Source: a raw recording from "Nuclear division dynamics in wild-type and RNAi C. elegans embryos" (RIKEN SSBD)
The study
A collection of 3D time-lapse DIC recordings of early C. elegans embryos, either wild type or with one gene silenced by RNAi, made to measure nuclear division dynamics.

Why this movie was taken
It is one recording of many and was not chosen for what it shows, so it may be uneventful. It films one embryo after RNAi of rnr-2 (C03C10.3), which encodes the small subunit of ribonucleotide reductase (general gene knowledge, not from the record). It is label-free DIC: there is no fluorescent marker, and contrast comes from refractive-index gradients. The six panels (3 across, 2 down) are six focal planes of the same embryo, 3.5 µm apart, in reading order, so a nucleus can pass from one panel to the next. Stated scale 0.158 µm per pixel; frames were shrunk, so it is unsure whether this applies to the pixels shown. 177 frames, 40 s apart, 0 to 117.3 min; time since fertilisation is not recorded and anterior is not marked. Each frame was divided by its median brightness, so overall brightness changes are not meaningful. 135 frames are missing and black, leaving about 42 usable; events in the gaps cannot be seen or timed. The other recordings listed with it are of wild-type (N2) embryos.

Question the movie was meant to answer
When rnr-2 is silenced, when and where do nuclei divide in the early embryo, and does this differ from wild type?

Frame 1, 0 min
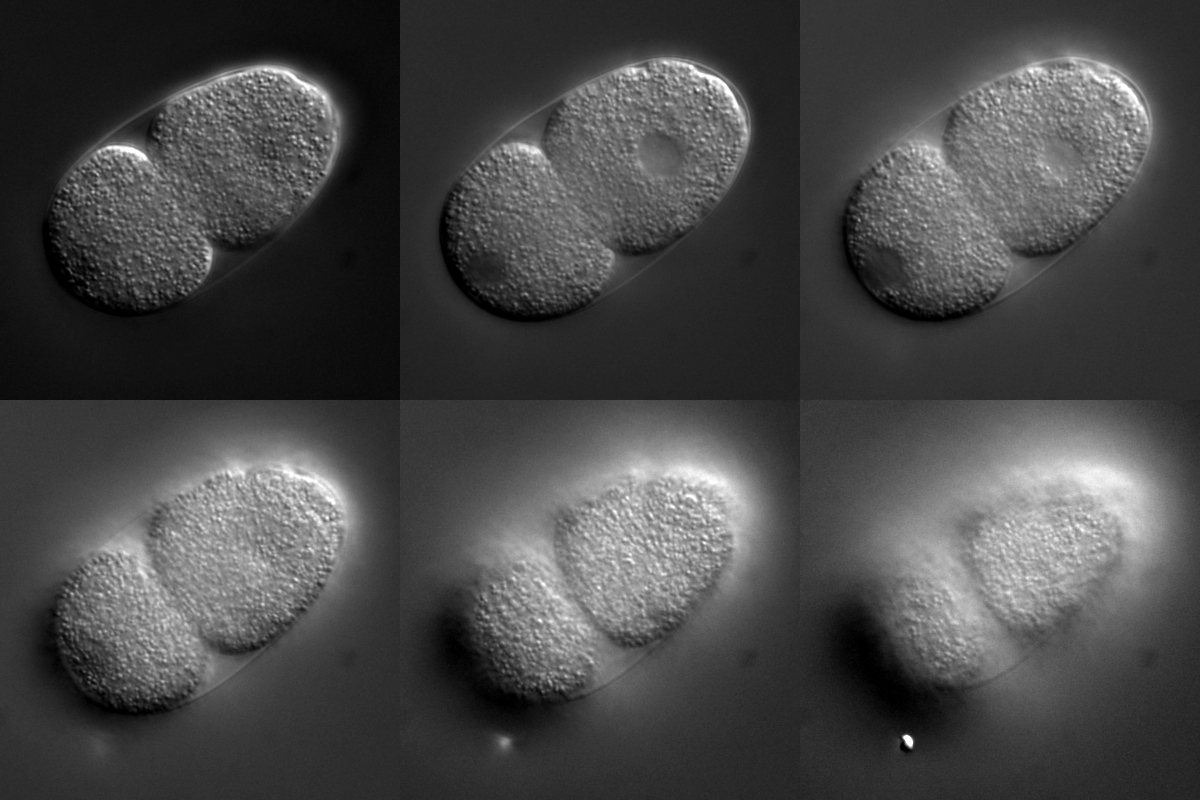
This is most likely a one-cell *C. elegans* zygote, pinched nearly in two by a deep pseudocleavage furrow, with its parental pronuclei still apart. The larger half holds a round, smooth nucleus about 7 µm across in the second and third planes, probably the maternal pronucleus. A fainter one, probably paternal, lies against the cortex of the far pole, which would make that pole posterior. Granular cytoplasm runs across the waist in those planes with no clear membrane. A two-cell embryo could look similar in one frame, but nuclei of wild-type two-cell embryos are larger and do not hug a pole.

Pseudocleavage is an actomyosin constriction that accompanies cortical flow while the zygote polarises; it normally relaxes without dividing the cell. Yolk granules roughen the cytoplasm in DIC, while pronuclei exclude them and look smooth.

Each S phase needs deoxynucleotides from ribonucleotide reductase, whose small subunit is RNR-2. In other work, depleting the large subunit RNR-1 delayed pronuclear envelope breakdown and gave chromatin bridges at the first division (PMC4521082), and nucleotide starvation delayed P1 more than AB (PMC5058509). This recording starts early enough to test the first cycle; the strength of the knockdown is unknown.

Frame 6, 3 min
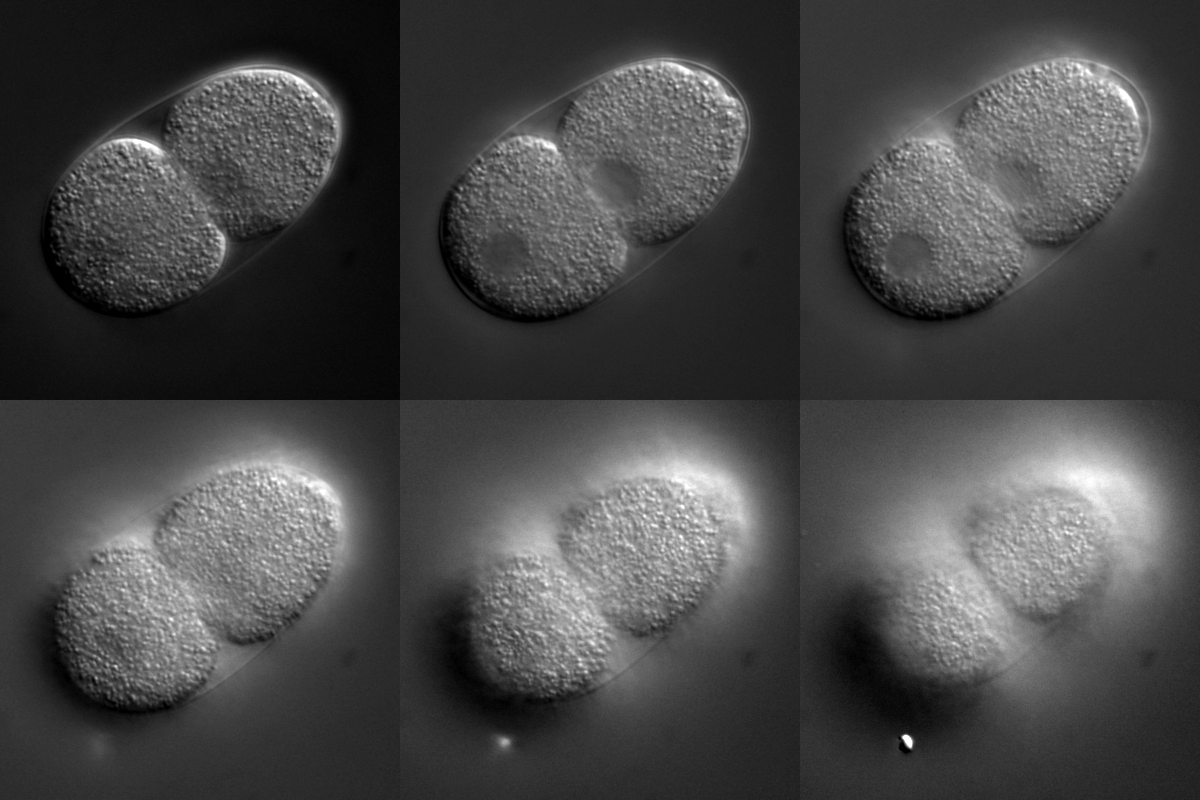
The maternal pronucleus is migrating toward the paternal one and has reached the pseudocleavage furrow, roughly the middle of the zygote. It has moved about 8 µm in 3.3 min and now presses against the waist, where its outline is less regular. The paternal pronucleus has left the posterior cortex slightly and is a clearer disc, from growth or better focus.

In wild type, microtubules from the sperm centrosomes and dynein carry the maternal pronucleus posteriorly, so this directed approach fits pronuclear migration. The zygote's cortex is contracting too: the anterior half has rounded and drawn back from the shell, and the furrow interface is more curved. Actomyosin tension, and flow within the anterior cytoplasm, may help the movement.

Both pronuclei still look intact, with no spindle. This stage is a useful clock: in other work, unstressed embryos took about 5 min from mid-migration to nuclear envelope breakdown, and nucleotide-starved ones about 23 min, while migration itself was not slowed (PMC5058509). An rnr-2 effect should therefore appear as a longer wait from here.

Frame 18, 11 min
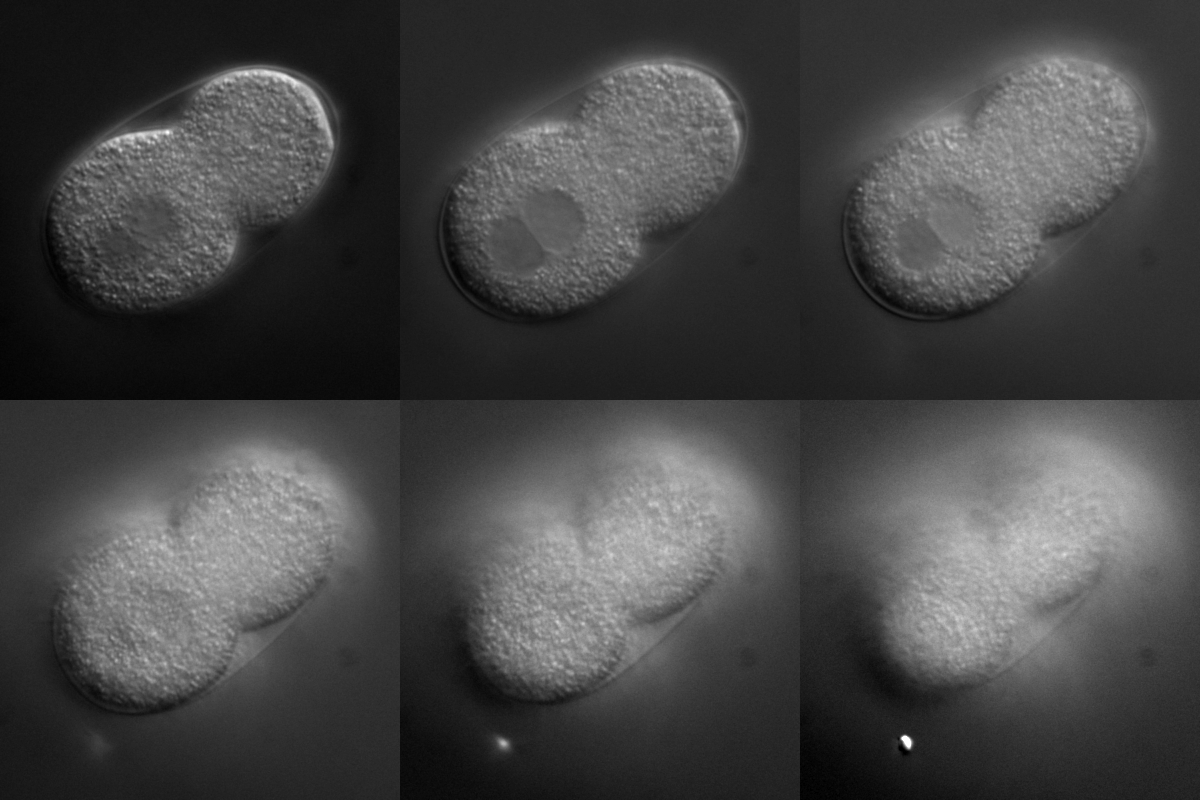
The zygote has brought its two pronuclei together. The maternal pronucleus has crossed the constriction and lies against the paternal one, with a straight border between two enlarged, smooth discs. The sharp interface is gone from the middle planes, leaving shallower notches as the pseudocleavage furrow relaxes.

In wild-type zygotes, dynein carries the maternal pronucleus along microtubules from the sperm centrosomes, while actomyosin makes the pseudocleavage furrow. Meeting normally occurs in the posterior half, so the half holding both nuclei is posterior. A regressing first cytokinesis could look similar, but two small nuclei approaching from opposite halves fit pronuclear migration far better.

Both outlines are sharp, so the envelopes are intact about 8 min after the maternal pronucleus reached mid-cell. Unstressed embryos usually break down their pronuclei about 5 min after that stage (PMC5058509). Successful migration says nothing about replication, because migration is not slowed by nucleotide starvation, but mitotic entry already looks late. Temperature and the unseen interval limit how far this can be pressed.

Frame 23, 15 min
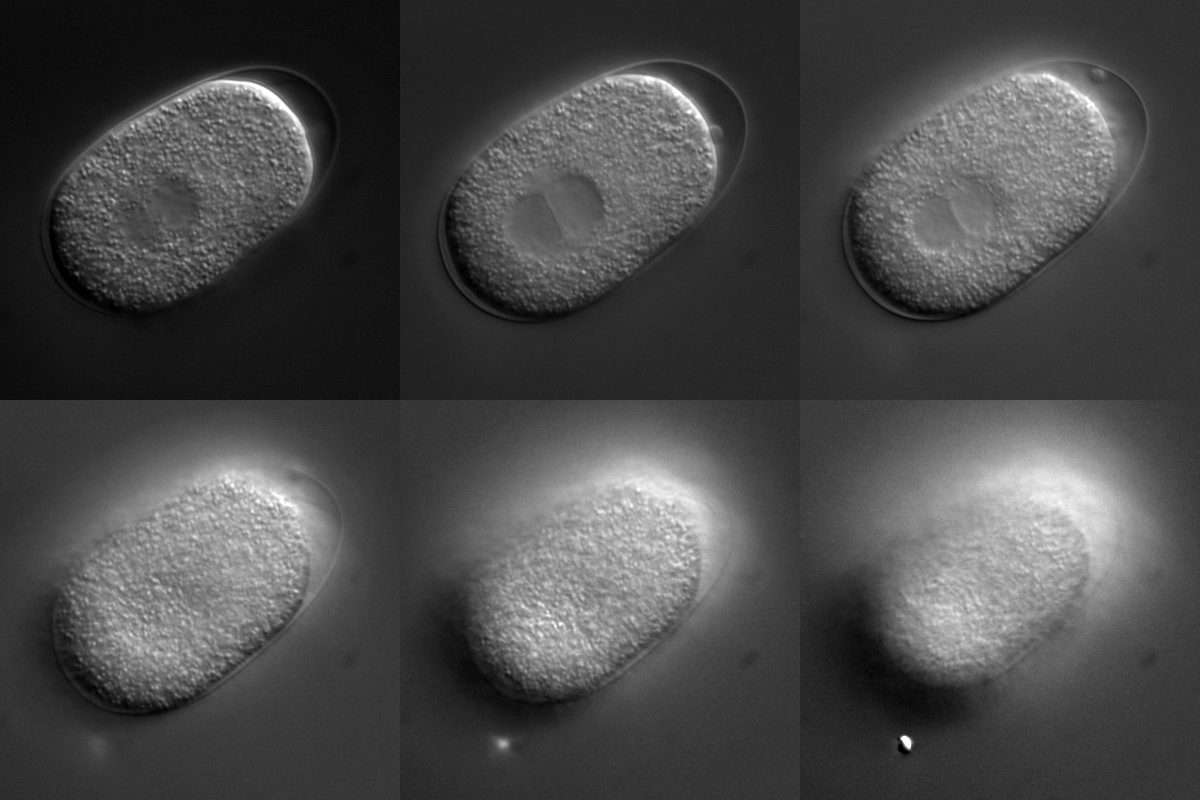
The zygote has finished relaxing its pseudocleavage furrow and is now carrying the joined pronuclei toward its centre. The constriction becomes shallower by 13 min and is gone by 15 min, leaving one smooth oval cell, which supports pseudocleavage over a regressing cytokinesis. As cytoplasm refills the waist, the cell shortens and draws back from the shell at the end away from the pronuclei. A small round body exposed there on the cell surface is probably a polar body, supporting that end as anterior.

The pair moves modestly away from the posterior pole and its flat shared border tilts slightly. In wild type, dynein acting on the centrosomal microtubules drives centration and a rotation that aligns the centrosomes with the long axis. Here the border remains roughly transverse, so rotation is probably incomplete.

Both outlines remain sharp and no spindle is visible, although the maternal pronucleus was at mid-cell more than 11 min ago. That is over twice the roughly 5 min unstressed embryos take from there to envelope breakdown (PMC5058509). A replication-checkpoint delay would produce this wait, although temperature or general ill health could contribute.

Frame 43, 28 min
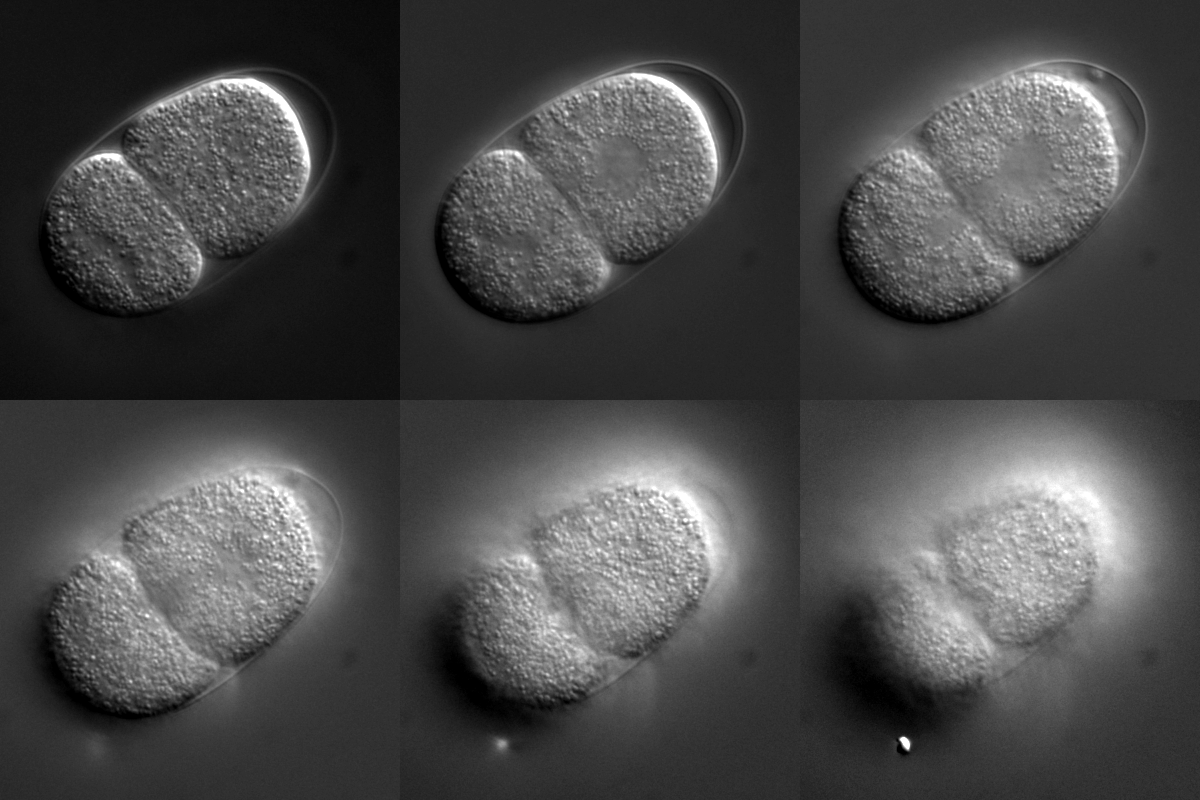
The zygote has centred its pronuclei, entered its first mitosis late, and cleaved unequally. By 19 min the pair sits at mid-cell with its shared border turned toward the long axis, completing most of the centration and rotation. Both pronuclei are still intact, and their combined profile has grown by roughly half since 13 min. At 20 min the outlines are fading, and by 20.7 min only a ragged clear zone remains, so envelopes broke down at about 20 min. That is about 17 min after the maternal pronucleus reached mid-cell, against about 5 min in unstressed embryos (PMC5058509). A delay here is what depletion of the partner subunit RNR-1 causes (PMC4521082), so a replication checkpoint probably held the cell.

The furrow itself falls in an unrecorded interval. By 28 min a continuous boundary separates larger AB from smaller P1, which inherits the end where the pronuclei met. PAR polarity, pulling the spindle posteriorly, probably worked.

AB holds only a diffuse, yolk-poor zone reaching toward P1, and P1 a smaller patch near the contact. About 8 min after breakdown, wild-type daughters already hold round nuclei 7-9 µm wide, so nuclear re-formation is probably poor. Torn or bridged chromatin could cause this, but DIC does not show DNA.

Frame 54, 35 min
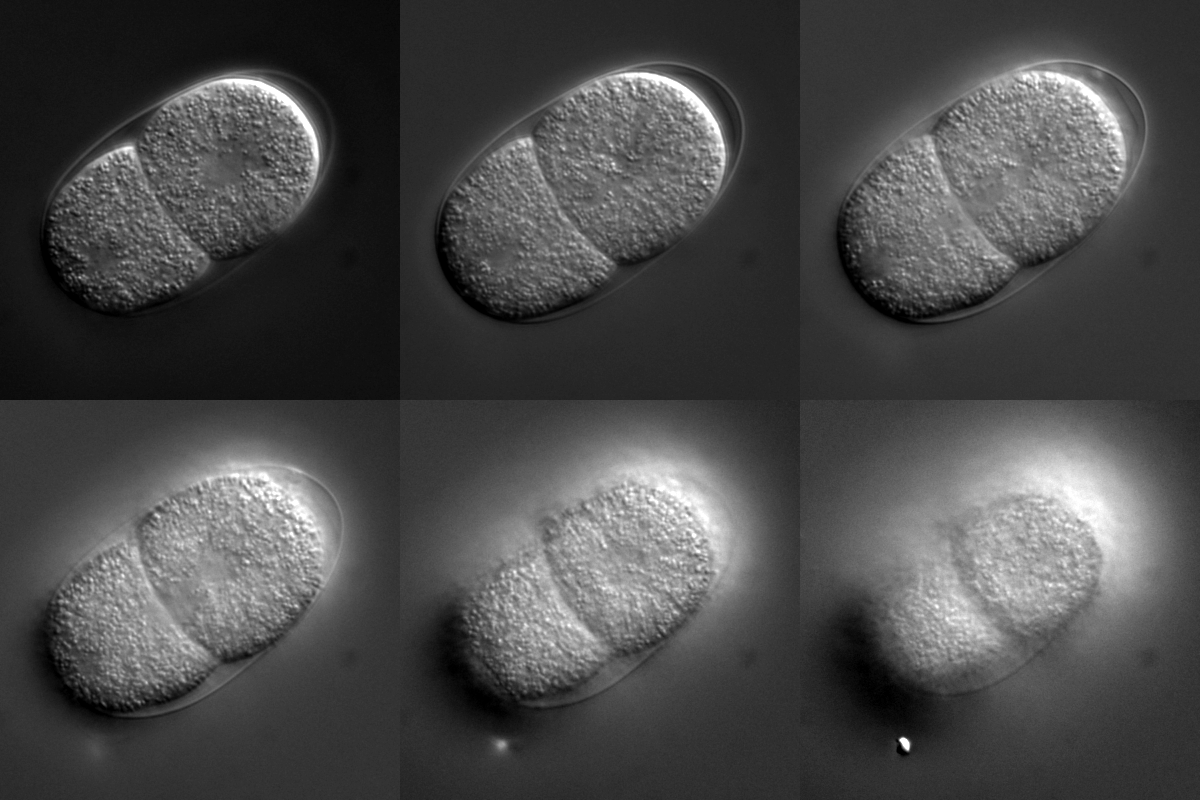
AB still has no recognisable nucleus and is probably organising two separated asters for its next division. By 35 min granules radiate around a clear centre in its first two planes, and a second clear patch lies deeper, in the third and fourth planes, closer to P1. These look like centrosomes whose microtubules exclude the yolk. AB could be in early mitosis with an oblique spindle, about 15 min after the zygote's envelopes broke down, when wild-type AB is also dividing. The missing rim does not show that, however, because it was already missing at 28 and 31 min, when wild-type AB carries a crisp nucleus 8-9 µm across. Poor nuclear re-formation after the first division explains the whole interval better.

AB has also become rounder and bulges into P1, consistent with a stiffening mitotic cortex, while P1 flattens against it and fills out the posterior shell. P1 shows only a small, ill-defined clear patch near its posterior end, so its cell-cycle stage is uncertain.

Neither cell has a furrow. Silencing rnr-2 has not stopped centrosomes from separating in AB, but completion of replication cannot be judged.

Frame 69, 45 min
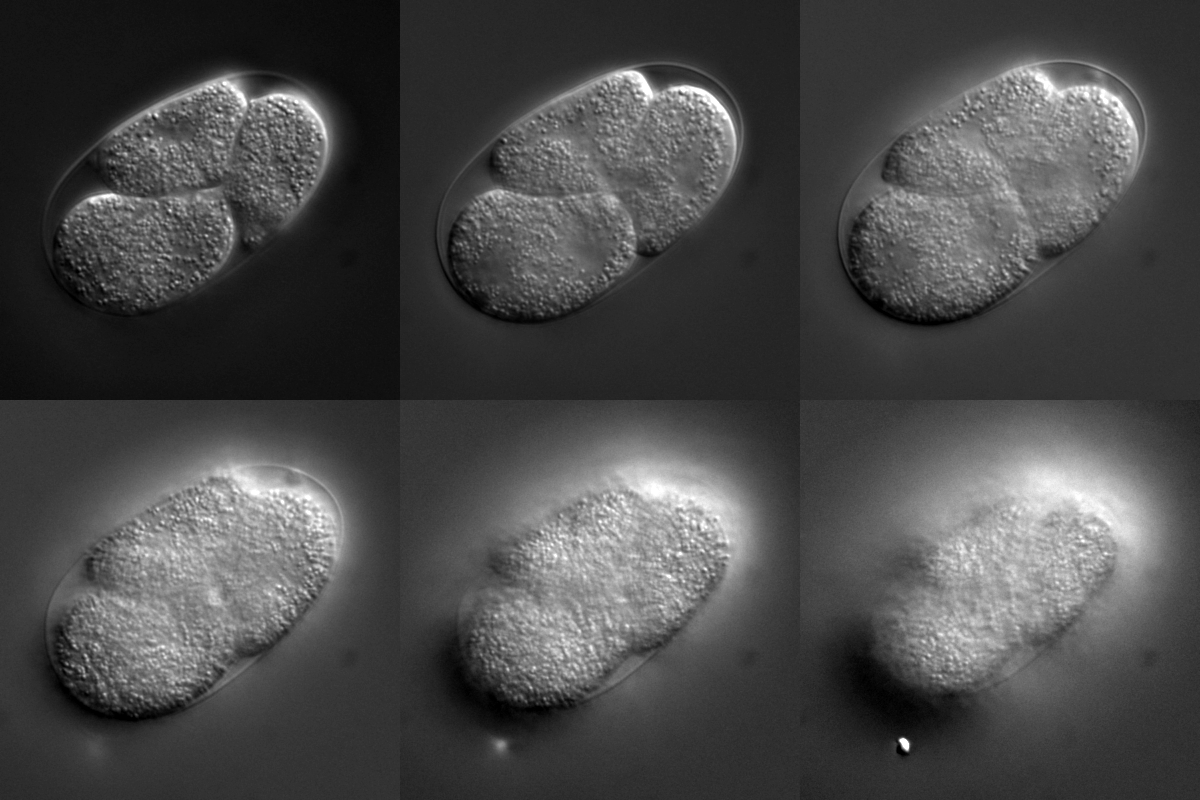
AB is dividing while P1 remains one cell. AB stays round at 38 min, but by 40 min it is blocky, with a clear band stretched across its middle planes. Wild-type AB looks like this in anaphase, just before it furrows. By 45 min a continuous boundary separates two daughters in the first plane, while deeper it fades to a notch opposite P1, so the furrow is probably still ingressing from one side. AB reaches the blocky stage 18-20 min after the zygote's envelopes broke down, against 15-16 min in three wild-type recordings, a modest delay.

The more posterior daughter has pushed alongside P1, displacing it sideways. This resembles the wild-type shift, in which an elongating AB skews inside the confining shell, so this daughter is provisionally ABp and the other ABa.

P1 rounds up at 40 min around a sharp clear patch, probably a centrosome, then lengthens, with faint clear areas toward both ends suggesting a spindle. P1 has not furrowed at 45 min, over 5 min after AB became blocky; in wild type it furrows about 3 min after that stage. A longer P1 lag fits a replication checkpoint, which acts more strongly in P1 (PMC5058509). AB's persistent lack of a crisp nucleus suggests chromosome damage without showing it.

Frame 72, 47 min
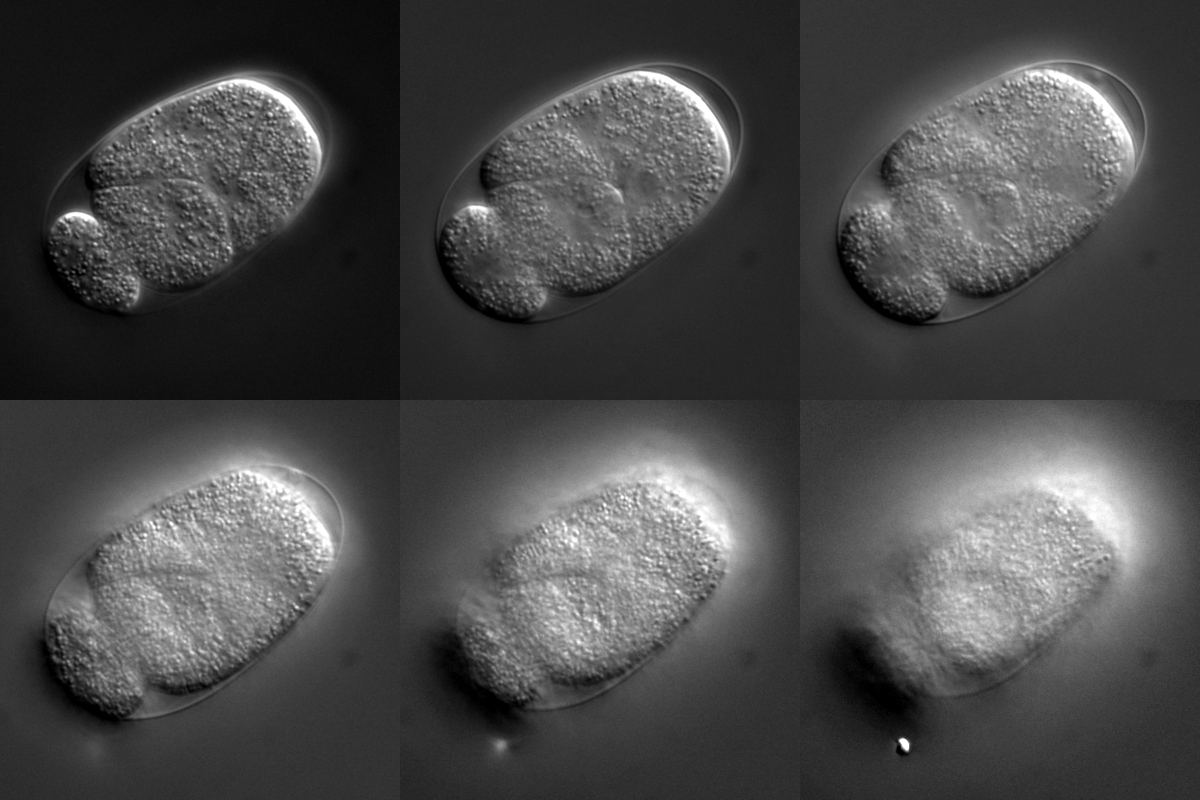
P1 cleaves while AB's new partition becomes hard to see. P1 shows no clear furrow at 46 min, but by 47 min deep indentations set off a small posterior cell, provisionally P2, from a larger one, EMS, pressed into AB. Their middle-plane boundary is unclear, so closure is not proven. The inequality suggests that polarised spindle positioning still works.

P1 furrows 25-27 min after the zygote's envelopes broke down, against about 18-19 min in wild-type recordings. This delay is larger than AB's, as expected when replication stress holds P1 longer (PMC5058509).

AB's outer notch is deep at 45 min, shallower at 46 min and smooth by 47 min. A faint line in the same place remains in the first plane, and weakly in the second at 47 min, so the daughters have probably flattened together rather than fused. Below that no partition is resolved, and the deeper furrow may be incomplete or may have slipped back. Incompletely replicated DNA can leave chromatin bridges across a closing furrow, but no bridge is resolved here, and a tilted partition would look the same. No crisp nuclei have reappeared.

